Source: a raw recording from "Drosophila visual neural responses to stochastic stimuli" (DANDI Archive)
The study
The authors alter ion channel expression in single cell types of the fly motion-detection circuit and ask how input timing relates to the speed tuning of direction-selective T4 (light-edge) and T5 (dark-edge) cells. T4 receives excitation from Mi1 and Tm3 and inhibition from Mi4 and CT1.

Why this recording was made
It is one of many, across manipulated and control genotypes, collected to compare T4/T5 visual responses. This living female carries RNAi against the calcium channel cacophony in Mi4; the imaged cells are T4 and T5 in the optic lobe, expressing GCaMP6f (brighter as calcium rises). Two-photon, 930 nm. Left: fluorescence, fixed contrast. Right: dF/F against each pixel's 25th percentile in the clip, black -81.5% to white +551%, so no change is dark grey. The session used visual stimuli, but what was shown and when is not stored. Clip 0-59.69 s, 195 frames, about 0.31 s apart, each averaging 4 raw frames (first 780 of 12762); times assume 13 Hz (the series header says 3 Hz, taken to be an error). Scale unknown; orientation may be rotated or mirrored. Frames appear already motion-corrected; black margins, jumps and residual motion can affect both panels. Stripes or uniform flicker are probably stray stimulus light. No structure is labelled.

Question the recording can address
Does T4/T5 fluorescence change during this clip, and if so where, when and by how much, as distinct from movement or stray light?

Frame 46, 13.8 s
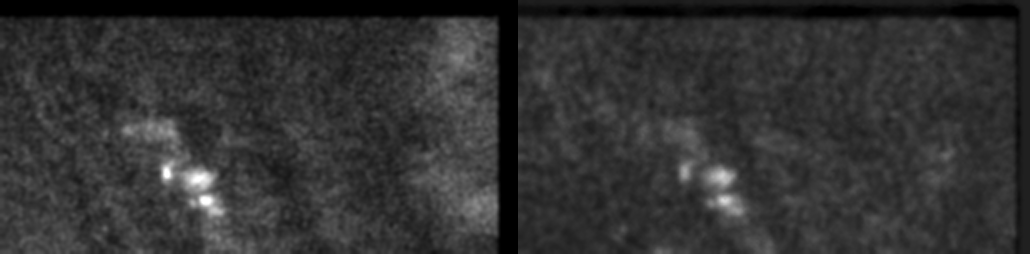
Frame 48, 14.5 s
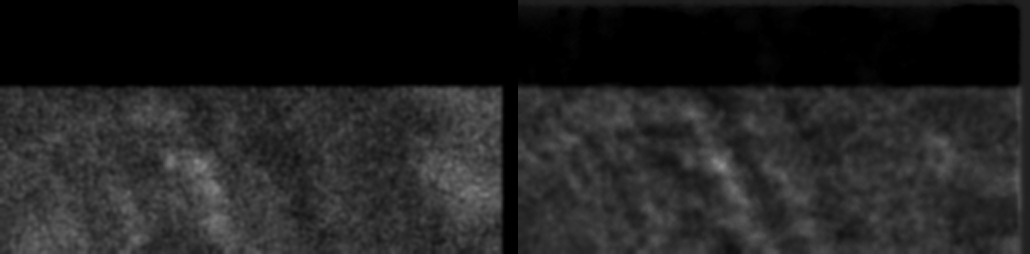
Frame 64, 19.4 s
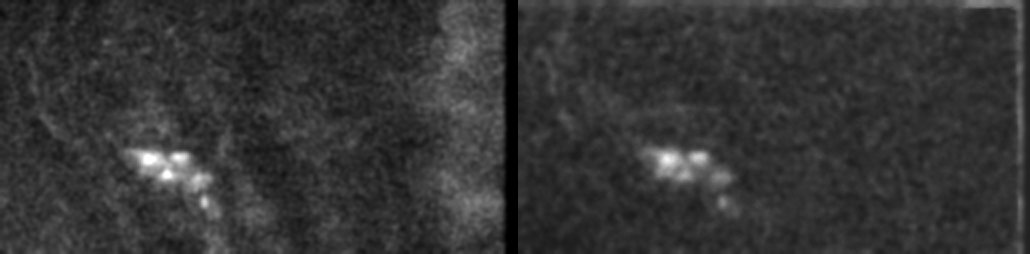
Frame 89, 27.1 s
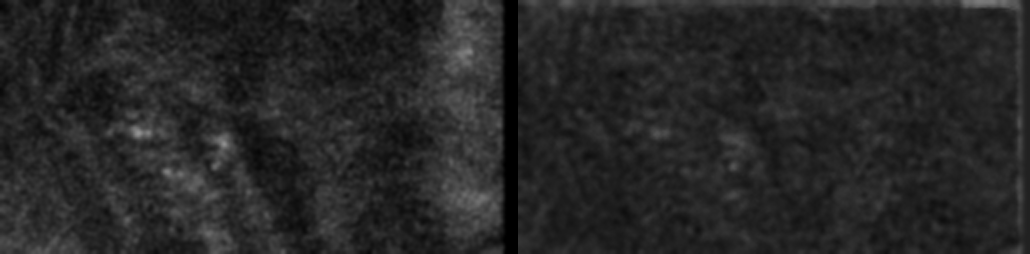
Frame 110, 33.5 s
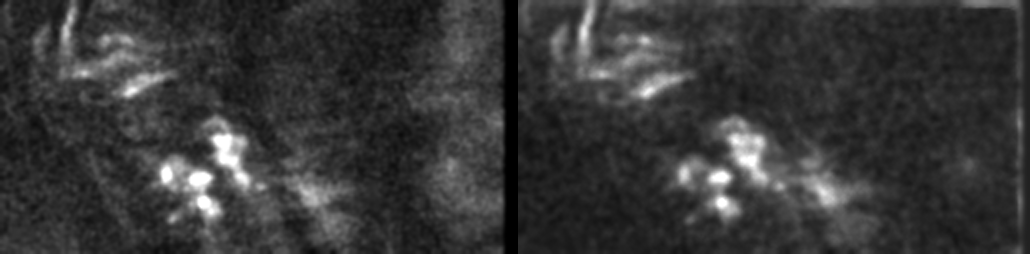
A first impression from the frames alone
One triplet of puncta responds in sweeps of opposite direction and possibly opposite polarity. Seen: three puncta with nearly the same spacing and position are bright in the inward light-phase sweep (13.5-13.8 s), the static interval (16.9, 18.5 s) and the outward sweep (33.5-34.2 s). A similar set lights in the inward falling-light sweep (25.5 s). At the falling-light outward sweep (45.8 s) the triplet is not clearly active while neighbours saturate. Known: single T4/T5 cells are strongly direction selective and prefer one edge polarity. Inference: each punctum may pool several terminals, may be a dendritic site with weaker selectivity, or selectivity may be reduced here. Less null-direction inhibition from Mi4 is one possible cause, but it cannot be tested without a control.

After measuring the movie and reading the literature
Three bright spots answer opposite light sweeps
In one fly's motion-vision centre, the same three tiny spots light up for two light sweeps that cross the tissue in opposite directions, most likely because each spot mixes several cells; one recording each way cannot tie this to the genetic change.

The tests that would settle the cause could not be run: there is no stimulus log, one pass of each sweep, no single-cell labelling and no matched control puncta. What follows is an observation in one fly.

The observation holds. Three compact puncta rise two- to nearly four-fold at 13.5, 17, 18.5, 25.5 and 33.7 s. At the outward dark sweep they sit on a falling baseline of 0.3-0.65 with no event. Their pattern in the outward light sweep matches earlier events at 0.87-0.88 in little-clipped frames; 20 comparison frames reach at most 0.37. So 3 of 3 puncta answer 2 of 2 light sweeps and 1 of 2 dark sweeps.

Stray light gives the stimulus timing, shared by six flies. Activity runs down the left layer in the first light and dark sweeps and up the right column in the second pair. Within the triplet the onset order also reverses: C is last in the first light sweep and first in the second. That points to a local drive crossing the puncta from either end. It is one trial each, within a single averaged frame, and clipping affects the second sweep.

I first read a Mi4-driver control site as a matched counter-example. Realignment removed it: its second-sweep rise is tissue movement. The Mi1-driver control does have two-way sites, 8 of 37 away from the tissue edge, but the two I inspected are thin processes, not puncta. So no compact equivalent was verified in five other movies. The knockdown explanation is not thereby supported: the other two knockdown flies give 1 of 18, weak, and 0 of 5. The bias toward two-way light rather than dark responses, 13/36 and 2/24 here, also appears in the Mi1 control, 8/37 and 1/30. Movies are too unlike for a rate comparison.

Pooling of several T4/T5 processes is the likeliest cause, at about even odds. Answering both polarities is expected, since T4 and T5 share layers, and a published pipeline filters pixels for polarity selectivity. Two things count against pooling: B and C do not divide into opposed pixel groups, though an edge of A leans outward, and the puncta co-vary on the plateau. Averaging, smoothing and optical thickness could all hide a division. Weakly selective compartments remain a serious rival.

The plateau events, under steady stray light, are unexplained. The source paper could not be read. Verdict: a sound observation in one fly, probably ordinary mixing, cause untested.

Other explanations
1. T4 null-direction suppression reduced by Mi4 knockdown, about 12%. For: light selectivity lost and dark kept at these puncta; no verified compact equivalent in 3 control flies. Against: the other two knockdown flies give 1/18 weak and 0/5; the same light-over-dark bias appears in the Mi1 control; direction-segregated layers persist in this fly.
2. Weakly selective compartments (dendrite, axon shaft), or an oblique preferred axis, or sweeps not truly opposite in visual space, about 25%. For: thin processes in this fly and the Mi1 control answer both sweeps. Against: nothing decisive; bundled axons would also be pooled.
3. Non-T4/T5 cell labelled by driver leak, about 5%. For: shared plateau events. No independent evidence.
4. Artefact (motion, stray light, spill from the right column), about 8%. For: clipping at 33.5 s, simultaneous right-column activity, residual motion; motion did create a false site in the Mi4 control. Against: triplet pattern matches at 0.87-0.88 in little-clipped frames against a comparison maximum of 0.37; the right column saturates at 45.8 s without the triplet; stray light changes only 20-40%.
Plateau events at 17 and 18.5 s are unexplained: spontaneous activity, unseen stimulus, or retinal movement (PMC10103069, abstract only).

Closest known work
Nearest: PMC8769539 (passages opened). T4/T5 terminals, GCaMP6f, ON and OFF edges; pixels failing a contrast-selectivity threshold of 0.2 are excluded 'to obtain clean T4 or T5 responses', so mixed-polarity pixels are allowed for. Differs: no two-way puncta described in the passages read.
PMC5582866 (passages opened): mean pixel direction index about 0.8; predicts that blocking null-side input affects selectivity, Mi4 being found mainly there. Differs: no such report in the passages read.
PMC13211874 (passages opened): blocking C2 raises T4 responses away from the preferred direction; cites suggested Mi4 null suppression. Differs: other cell.
PMC5047565 (passages opened): a diagonal motion's region overlaps those of the two other cardinal directions by 3-6%. Differs: region-level, not puncta.
PMC8371135 (passages opened): T5 inputs, only background.
PMC10103069 (not opened, abstract only): retinal movements.
Left as new: one triplet's reversed onset order in one fly.

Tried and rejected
- Mi4-control site as a matched counter-example: withdrawn, motion artefact after realignment (its frame-to-reference match was only 0.44-0.63, so the alignment itself is rough).
- Mi1-control sites as matched puncta: withdrawn for those inspected, thin processes.
- Motion, stray light and spill as sole cause in the main fly: judged unlikely.
- Two clean opposed pixel groups: not seen in B or C, partial lean in A.
- Time-reversed stray light as proof of opposite edges: inconclusive; opposite direction rests on tissue kymographs.
- Pixel fractions across flies: dominated by noise in dim movies, replaced by site counts.
- A check stopped on an unsupported argument; remainder redone in a check.
- Processing: each shown frame averages 4 raw frames (0.31 s) and is smoothed 1 px. That can merge neighbouring cells and successive responses, and blurs onset order; it cannot place a response in two sweeps 20 s apart. The clip is the first 780 of 12762 raw frames, so repeats were not seen. One optical plane, not a projection, but its thickness can pool cells.

